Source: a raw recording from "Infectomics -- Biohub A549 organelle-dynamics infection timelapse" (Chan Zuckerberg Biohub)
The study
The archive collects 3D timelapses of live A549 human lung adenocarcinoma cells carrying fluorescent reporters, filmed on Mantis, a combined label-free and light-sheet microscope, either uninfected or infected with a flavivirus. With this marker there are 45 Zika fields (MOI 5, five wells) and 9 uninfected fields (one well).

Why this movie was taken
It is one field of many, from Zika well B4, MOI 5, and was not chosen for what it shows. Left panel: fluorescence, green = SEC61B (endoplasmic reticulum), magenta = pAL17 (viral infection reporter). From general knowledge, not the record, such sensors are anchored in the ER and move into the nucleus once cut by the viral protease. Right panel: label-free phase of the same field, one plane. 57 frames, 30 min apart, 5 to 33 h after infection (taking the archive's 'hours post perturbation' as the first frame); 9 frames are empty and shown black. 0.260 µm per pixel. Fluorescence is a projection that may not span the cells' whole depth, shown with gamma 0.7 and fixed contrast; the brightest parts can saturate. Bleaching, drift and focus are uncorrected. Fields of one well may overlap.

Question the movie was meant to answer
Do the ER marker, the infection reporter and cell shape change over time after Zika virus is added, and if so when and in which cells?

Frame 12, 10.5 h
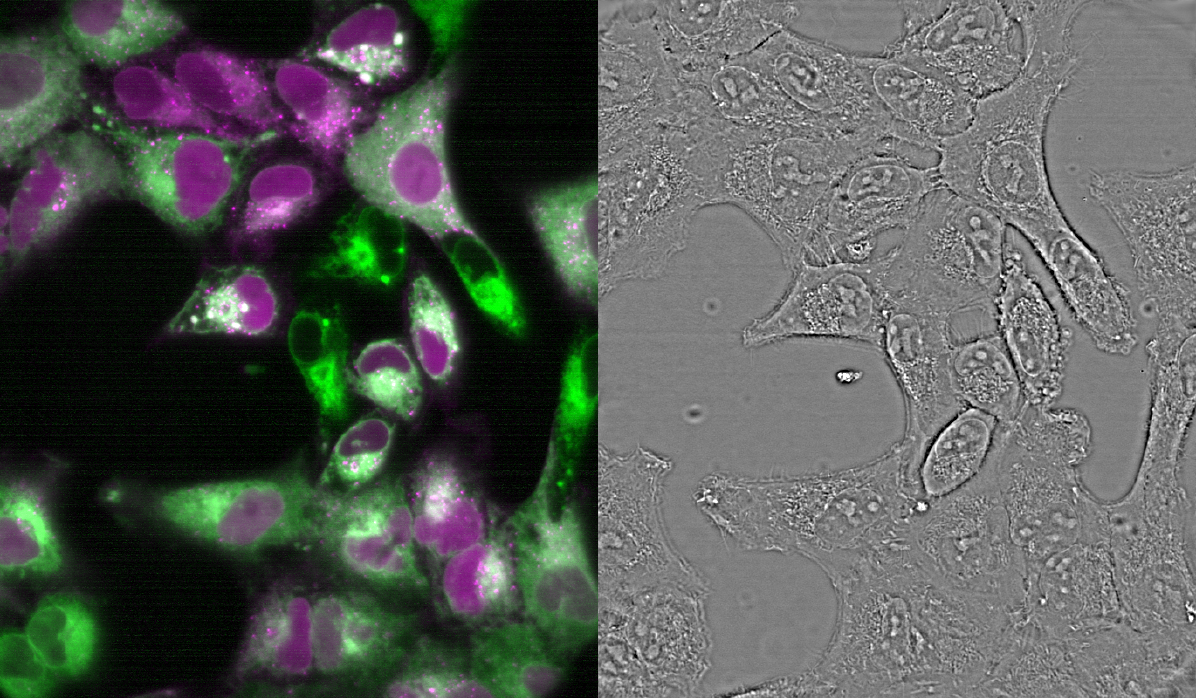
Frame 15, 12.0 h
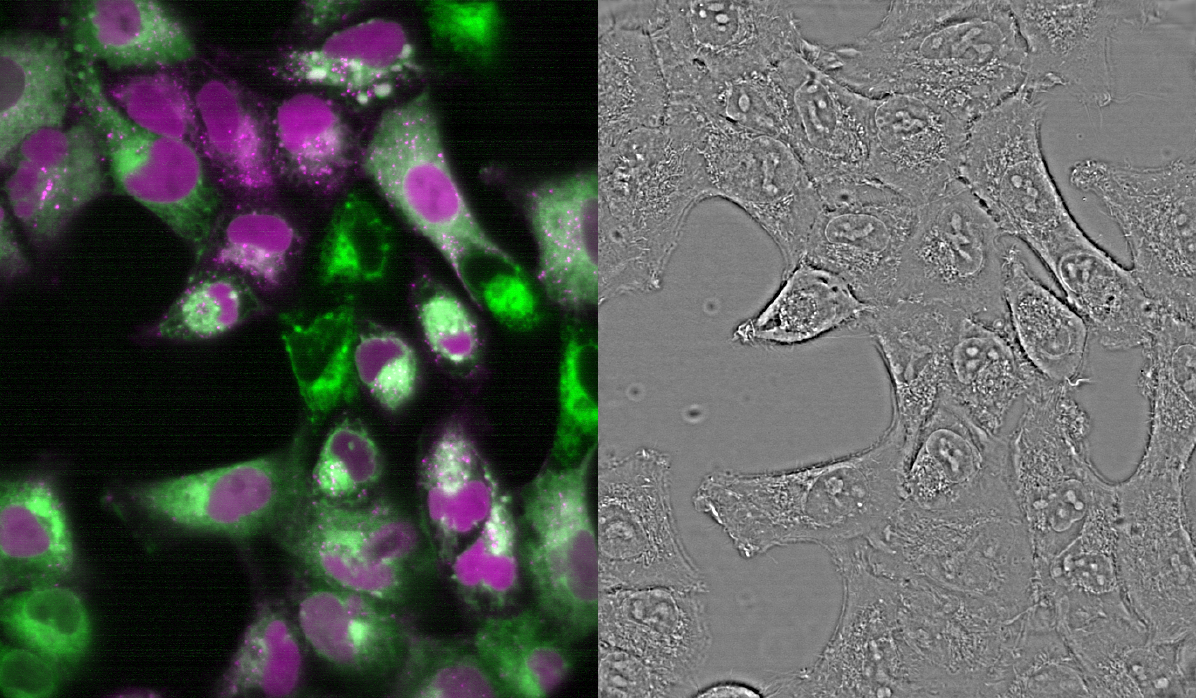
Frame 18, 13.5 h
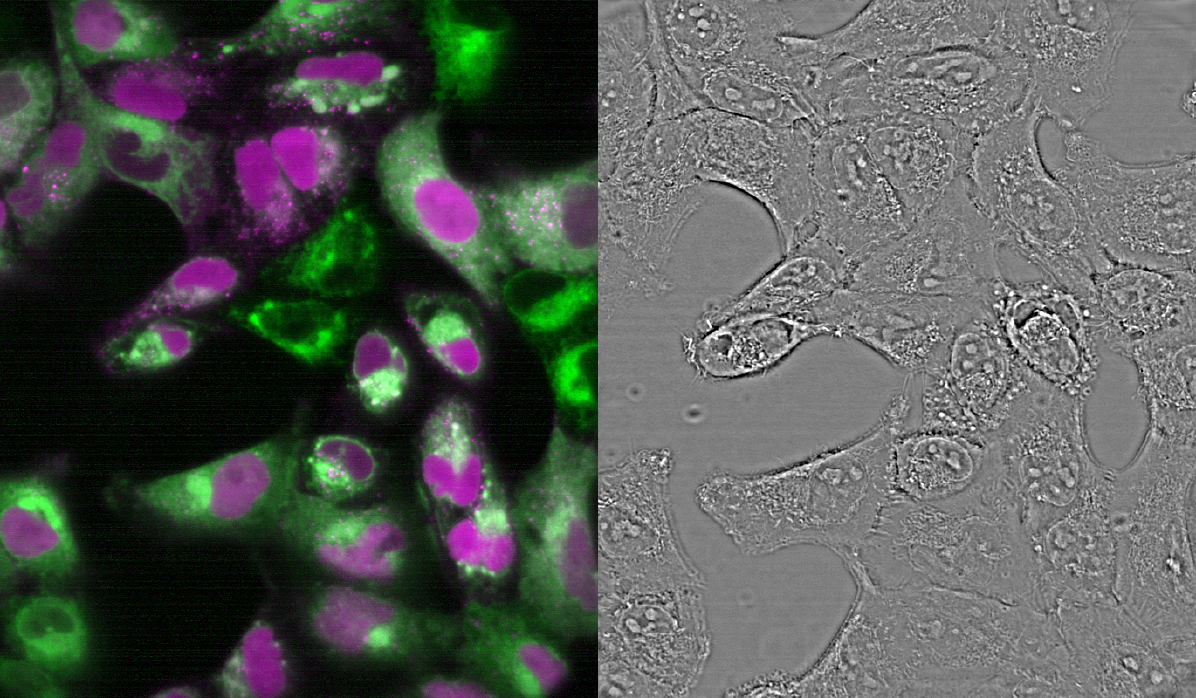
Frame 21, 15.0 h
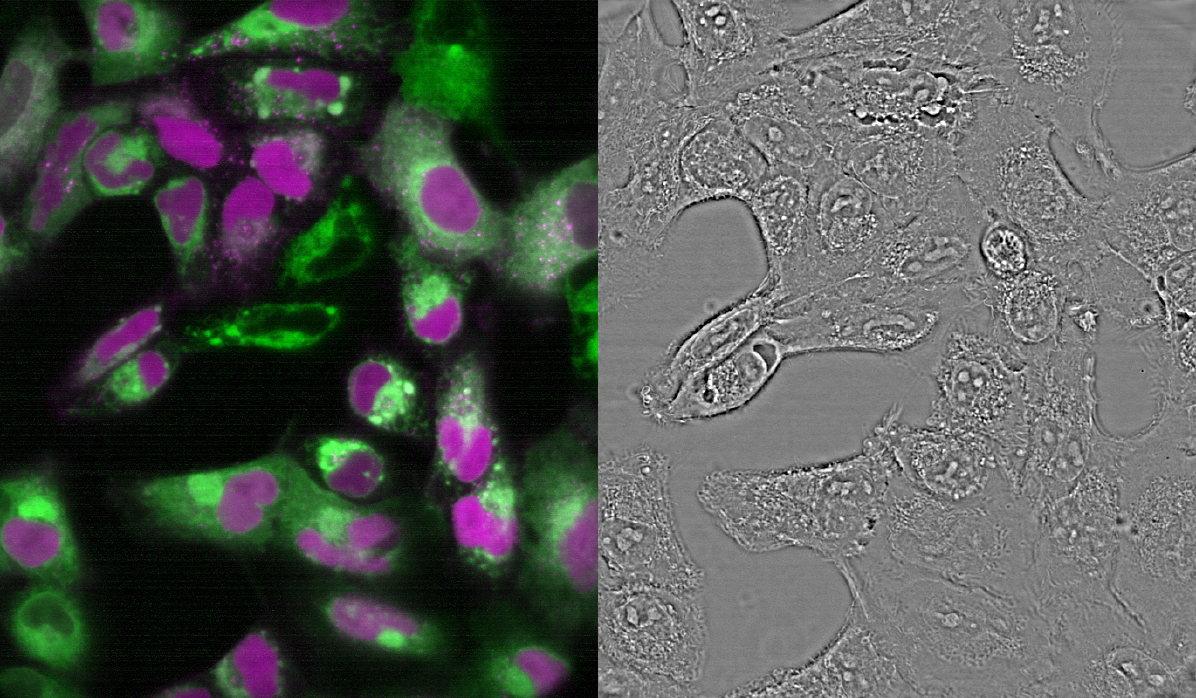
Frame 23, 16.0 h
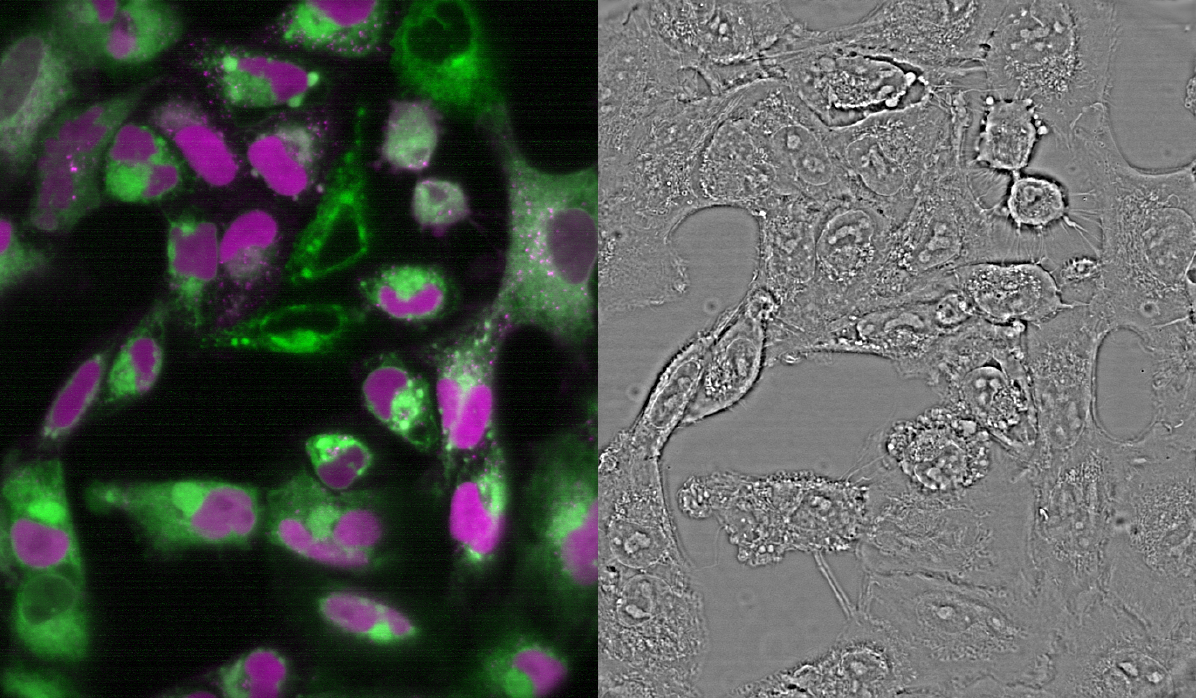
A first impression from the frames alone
The compact ER mass seems to dissolve at mitosis and re-form in a daughter within about an hour. At 13.0 h this pAL17-converted cell has dense SEC61B in its nuclear notch. At 13.5 h nuclear pAL17 is lost and SEC61B is a lacy network. Two daughters exist by 14.5 h, and by 15.0 h one again has dense ER pressed into a lobed nucleus. Mitosis normally disperses perinuclear ER and reorganises microtubules and intermediate filaments. The mass therefore behaves as something held together by interphase cytoskeleton, not as a solid product that slowly accumulates. Inference: if it is a viral replication compartment, mitosis would scatter it and it could reassemble far faster than it first formed. The alternative is ordinary post-mitotic ER and Golgi gathering at the centrosome, which also occurs in daughters at 6.5 h.

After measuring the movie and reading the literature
Zika-infected cells' ER clump loosens, returns after division
In two of two measured Zika-infected cells with a dense clump of endoplasmic reticulum, the clump loosened during division and dense patches were back in both daughters within half an hour to an hour, but a cell without a clear clump did nearly the same, so the clump itself need not be what is rebuilt.

What could not be tested comes first: there was no centrosome, cytoskeleton or viral replication marker, no 3D stack, and one frame per 30 min. Whether the ER mass is a replication compartment, and what holds it together, is therefore open.

The cell the first reader pointed to does divide. From 10.5 to 13.0 h this sensor-converted cell has a dense block of SEC61B-labelled ER at its nucleus, in a notch by 12.5-13.0 h. At 13.5 h the nuclear reporter has faded and far ER is lacy, but the block keeps its dense area (954 against 985 px), although its shape and contrast have begun to loosen. At 14.0 h, when phase shows a round cell, it is down to 329 px, then a one-sided crescent in one daughter at 14.5 h. By 15.0-15.5 h both daughters hold dense ER, the larger patch in that one.

A second clearly massed cell, in well B2, does the same: dense as the nucleus opens at 12.5 h, loosened at 13.0 h, compact in both daughters by 13.5-14.0 h. So loosening and rapid return hold in 2 of 2 clearly massed cells, both in wells B4 and B2; wells A3 and A4 were only browsed.

Several measurements limit the reading. An infected cell with no compact mass also made two daughters with dense masses about an hour after dividing, so no earlier mass is needed. One of four uninfected divisions gathered ER to an overlapping degree, then relaxed within about two hours. A distinct remnant was seen in only 1 of 2 massed cells; in B2 the dense fraction fell to 0.07-0.08. The massed pairs' unequal total ER (up to about 2:1) overlaps an infected pair without a mass (1.4-1.8) and one uninfected pair (1.7). In favour of a remnant, 3 of 4 infected divisions kept some dense ER when 4 of 4 uninfected ones kept almost none, and peak density just after division was nearly twofold different between daughters only in the two massed cells.

The projection could have produced part of the loosening, because total signal halves as the cell rounds. It is less likely to explain dense ER returning on spreading, but does not rule out a mass hidden above the imaged depth.

The nearest work is PMC13288479, which describes one-sided, vimentin-caged Zika and West Nile clusters in A549 cells but, in the passages read, not their passage through division. There, established West Nile clusters survived short nocodazole, and PMC10754076 found compartment dynamics independent of microtubules. Ordinary mitotic ER remodelling (PMC13337110) is the better-supported cause. What is new is a live two-cell sequence, of moderate interest.

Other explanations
1) A physical remnant survives and seeds the mass mainly in one daughter (about 25%). For: one-sided crescent in B4 cell 1 at 14.0-14.5 h, and residual hot fraction 0.07-0.25 in 3 of 4 infected divisions against 0.00-0.01 in 4 of 4 uninfected. Daughter peak-density ratio just after division was 1.96 and 1.89 in the two massed cells, against 1.23-1.27 in the other two infected pairs and 1.04-1.39 in uninfected pairs. Against: in B2 cell 1 the hot fraction fell to 0.07-0.08, so a distinct remnant is seen in only 1 of 2. Total-ER ratios of massed pairs (1.3-2.1 and 1.6-2.0) overlap the infected pair without a mass (1.4-1.8) and one uninfected pair (1.7, one frame), so unequal sharing is not specific to a mass; B2 cell 2 shared nearly evenly (1.1-1.3). Totals were not corrected for daughter size.

2) Optics (about 10% as main cause of the apparent loosening, probably a contributor): rounding moves ER out of the projection. For: total signal halves. Against: disc/median also falls, and ER looks annular.

3) A solid aggresome-like body passed whole to one daughter (about 5%). For: precedent in PMC1750924. Against: density falls in division and both daughters regain dense ER in 2 of 2.

4) Remaining 5%: other. The first reader's claim that interphase cytoskeleton holds the mass together is an untested mechanism that could sit under any of these. Published evidence is mixed: compartment growth, merging and movement were independent of microtubules and actin (PMC10754076); in West Nile-infected A549 cells early nocodazole prevented the one-sided cluster but 2 h of it did not disperse an established one (PMC13288479). So loss of interphase microtubules alone is a poor explanation for loosening.

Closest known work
Nearest: PMC13288479 (opened at matched passages). Zika and West Nile in A549: one-sided clusters of replication vesicles and modified ER at the MTOC with a vimentin cage, called aggresome-like. Same cell line and virus, similar shape. The immunofluorescence is of fixed cells; no passage returned follows a dividing infected cell. What is left as new is only the live sequence through division in 2 clearly massed cells.

PMC10754076 (opened at matched passages): live imaging of flavivirus concentrating ER in perinuclear compartments, independent of microtubules and actin. The word search returned no passage on host mitosis or daughter cells.

PMC1750924 (opened at matched passages): aggresomes pass through mitosis to one daughter. Differs: polyglutamine aggregates, no virus, only one daughter inherits.

PMC13337110 (opened at matched passages): mitotic ER leaves its asymmetric interphase pattern and wild-type HeLa daughters inherit similar amounts; RTN4 loss makes this unequal. Explains ordinary loosening; no virus.

PMC9640912 (opened by word search): live ER reporter in dengue; no match for mitosis, cell division or daughter.

PMC5180086 (not opened; search listing only): Zika mitosis abnormalities in neural progenitors.

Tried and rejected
Blank or repeated frames: only frame 9 is black. Saturation: none in the crop. Circle radius: the massed cells' post-division ratios hold at 0.85-1.1 times, but B2 cell 2 and some uninfected pairs shift with radius. Mass already dissolved at 13.5 h: rejected on area, though shape and contrast metrics had begun to fall. 'Reassembles far faster than it first formed': not established, since first formation was not measured. Unequal total ER as a signature of a mass: rejected, because an infected pair without one (1.4-1.8) and one uninfected pair (1.7) overlap. Lobed nuclei as specific to infection: rejected, seen in uninfected daughters. Not run: daughter-size normalisation, blind outlines, 3D, measurement in A3 and A4.

